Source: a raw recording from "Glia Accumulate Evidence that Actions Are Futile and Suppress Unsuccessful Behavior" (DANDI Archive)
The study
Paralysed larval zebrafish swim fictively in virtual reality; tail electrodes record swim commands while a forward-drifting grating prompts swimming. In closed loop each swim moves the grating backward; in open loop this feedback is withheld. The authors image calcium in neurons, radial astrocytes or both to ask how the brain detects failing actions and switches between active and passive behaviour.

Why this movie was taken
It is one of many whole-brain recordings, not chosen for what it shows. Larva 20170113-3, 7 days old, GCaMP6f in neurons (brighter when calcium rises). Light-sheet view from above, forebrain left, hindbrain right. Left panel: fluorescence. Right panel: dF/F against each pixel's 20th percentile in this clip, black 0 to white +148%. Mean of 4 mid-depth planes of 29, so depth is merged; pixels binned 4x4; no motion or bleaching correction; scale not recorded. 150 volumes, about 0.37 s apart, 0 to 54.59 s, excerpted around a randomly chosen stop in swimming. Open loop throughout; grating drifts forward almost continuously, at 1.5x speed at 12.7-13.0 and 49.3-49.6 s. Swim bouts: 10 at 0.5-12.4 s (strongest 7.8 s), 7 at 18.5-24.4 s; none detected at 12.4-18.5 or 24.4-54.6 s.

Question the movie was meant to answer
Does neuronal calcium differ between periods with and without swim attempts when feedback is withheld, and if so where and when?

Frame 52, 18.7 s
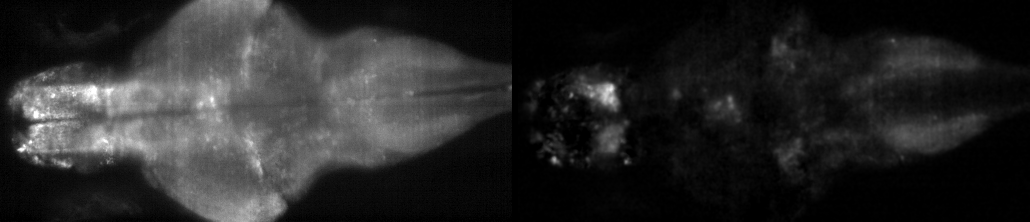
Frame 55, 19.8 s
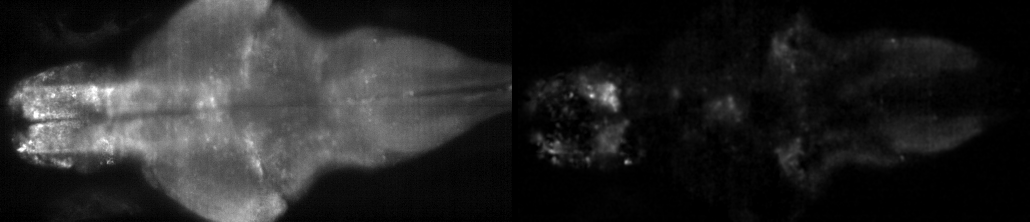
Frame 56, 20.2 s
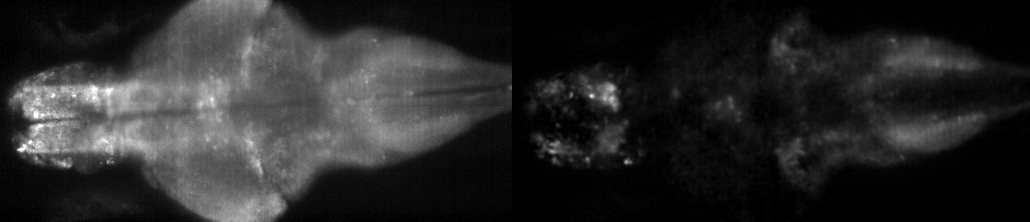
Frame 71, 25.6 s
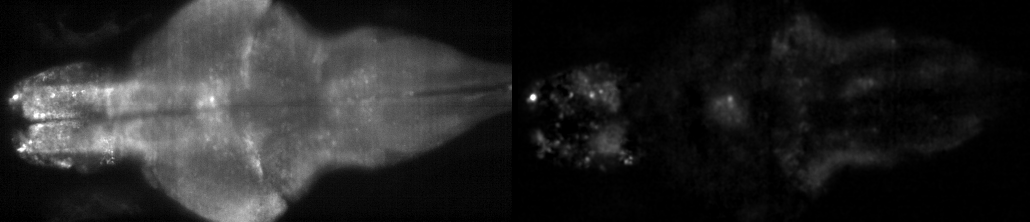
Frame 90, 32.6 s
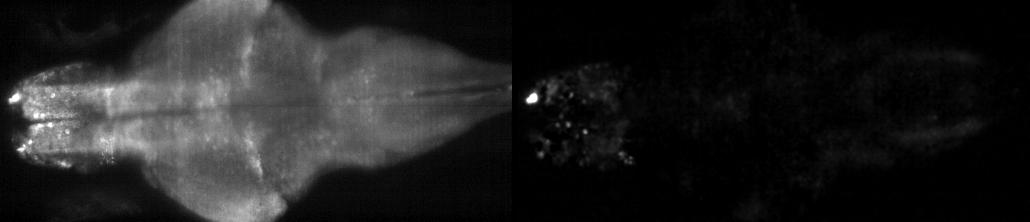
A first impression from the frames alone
A midline cluster ignores strong hindbrain recruitments, rebounds with weaker late ones and outlasts swimming. Seen: the cluster is very strong during the first swimming period and decays over about 5 s in the first pause. It does not rebound with the bright flank recruitments at 18.7 and 20.2 s. It then climbs in steps at 21.6, 23.1 and 24.5 s, when hindbrain signal is weak, and subsides by 32.6 s. It is therefore not a scaled copy of hindbrain motor calcium and not a steady report of drift. Inference: a leaky sum over one kind of attempt, or an arousal or effort state. It is not a neuronal signal that holds the pause, because it is lowest when the fish is most passive.

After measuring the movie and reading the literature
Midbrain cluster answers some swim bursts more
In one zebrafish larva, a group of neurons near the midline of the midbrain responded weakly or not at all to the first two of five bursts of swim-related brain activity and strongly to the last three, then faded over several seconds; this did not clearly repeat in three other fish.

Two tests limit this finding. The uneven response was not reproduced robustly in any of three other fish, and the decisive test, power and timing of each swim bout, cannot be run because those values are not in the files available.

Within the main movie, the uneven response is there. The larva swims without feedback, pauses, makes a second run of attempts from 18.5 to 24.4 s, and then stays passive. Five hindbrain bursts are visible in the second run. The midline cluster steps up at 3 of 5 and responds weakly or not at all at the first 2 of 5. Its largest early input is at most 0.39 of its smallest late one, across four backgrounds and four decay constants. How close to zero the early responses are depends on background: 0.10 and 0.02 with a ring subtracted, 1.38 and 1.36 with none. 'Ignores' is therefore too strong. Five events give a 1 in 10 chance of this clean split.

The selectivity is concentrated in the cluster, with 562-584 of 918 pixels meeting the criterion for decay constants of 4.0-5.6 s, against 58-59 of 23,191 in the hindbrain. It falls to 94 of 918 if a 1 s decay is assumed, and a small caudal patch shares it.

The late bursts are weak only in the rostral flanks. Caudal columns are comparable: 0.19 and 0.32 early, 0.25, 0.36 and 0.26 late. A leaky caudal drive fits most of the trace (R2 0.989 after 11 s) but misses individual bursts. Decay after swimming is a single exponential of 5.4-5.8 s, so 'outlasts swimming' could be slow cellular calcium; the medial hindbrain is also slow.

Evidence against my reading: a flank-rich burst at 12.5 s was answered; the skipped bursts are symmetric, unlike turns; flank activity begins before the first detected bout and recurs seven times without detected swims, so the early bursts may not be pure swim attempts. In other fish, weakened bursts number 1 of 6 with background and 0 of 6 without, 0 of 10, and 1 of 38 with the burst changing by method.

Averaging four planes could mix cell groups and alter apparent selectivity. Motion and clipping do not explain the late steps. The clip was chosen around a stop in swimming and is one excerpt of one fish.

I favour a tegmental motor-related group near the nMLF recruited unevenly by bouts. Cause, identity and any role in giving up are untested. That it does not hold the pause is seen: it falls to baseline during passivity. The nearest paper opened, PMC10545542, separates forward and steering brainstem groups; the Cell 2019 text could not be opened.

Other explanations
1. Vigour through one slow kernel with a threshold, no bout-type code: about 25%, overlapping the above. For: the largest early rise follows the strongest bout at 7.8 s; caudal signal as a leaky drive gives R2 0.989 after 11 s. Against: R2 is 0.82 at 17.6-29 s, and caudal input ranks overlap (largest early 0.32, smallest late 0.25), so a threshold on that proxy fails. True power is untested.

2. The first two bursts are partly not swim attempts: about 10%. For: flank signal rises at 17.6-18.0 s, before the first detected bout at 18.5 s, and 7 flank transients after 25 s have no detected swim; the cluster input at those is -0.34 to 0.69. Against: caudal columns also rise at 18.7 and 20.2 s.

3. Arousal, effort or futility state, for example Edinger-Westphal-like peptidergic cells medial to the nMLF: about 10%. Against: inputs are frame-sharp; the main clip is open loop throughout. In 20170113-4, closed-loop peak 0.10 against 0.15 predicted, too small to use.

4. Eye-movement neurons: a few per cent; eyes not recorded.

5. Artefact of processing: about 5%. Drift and clipping do not explain the late steps. The four-plane mean may mix overlapping cell groups or add out-of-focus light, which would alter the apparent selectivity.

6. A neuronal signal holding the pause: not supported; it decays to baseline while the fish stays passive.

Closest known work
Nearest, PMC10545542 (passages read). Same: brainstem motor populations divide into forward and steering groups; medial caudal-medulla neurons encode forward oscillations; the nMLF lies next to the oculomotor nucleus. Left as new: a midline midbrain cluster responding unequally to successive bursts in open loop, with about 5.5 s decay, in one fish.
PMC12119039 (passages read): nMLF anatomy rostral to the oculomotor nucleus; cites steering and tail-bend roles.
PMC13719168 (passages read): Edinger-Westphal homologue medial to the nMLF; medial and lateral nMLF with distinct locomotor roles (citing Berg 2023). Candidate identities only.
PMC12889612 (passages read): same futility paradigm; overall activity higher in futile trials, then declining. Not this cluster in the passages read.
PMC12265949 (passages read): norepinephrine-astroglia-adenosine pathway.
Severi 2014, Thiele 2014 and Berg 2023 were seen only as citations.

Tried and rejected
- Drift, at most 0.25 px; clipping, early only; never-clipped pixels keep the steps.
- Leaky copy of hindbrain flank: R2 0.23 and 0.44 at 17.6-29 s. Leaky copy or threshold on the caudal column: fails by event.
- 'Complete silence at 18.7 and 20.2 s': withdrawn, 1.4 with noise 0.34 without background subtraction.
- 'No hindbrain area shares the pattern': withdrawn, a small caudal patch does.
- Repeat in other fish: 0 of 3 robustly.
- Flank-type bursts always skipped: no; 12.5 s was answered, and in 20170113-2 the weak case is flank-poor.
- Sub-populations in the cluster: tau 5.0-7.0 s, all regions favour the late bursts.
- Slow decay unique to the cluster: no; medial hindbrain 3.8-4.0 s.

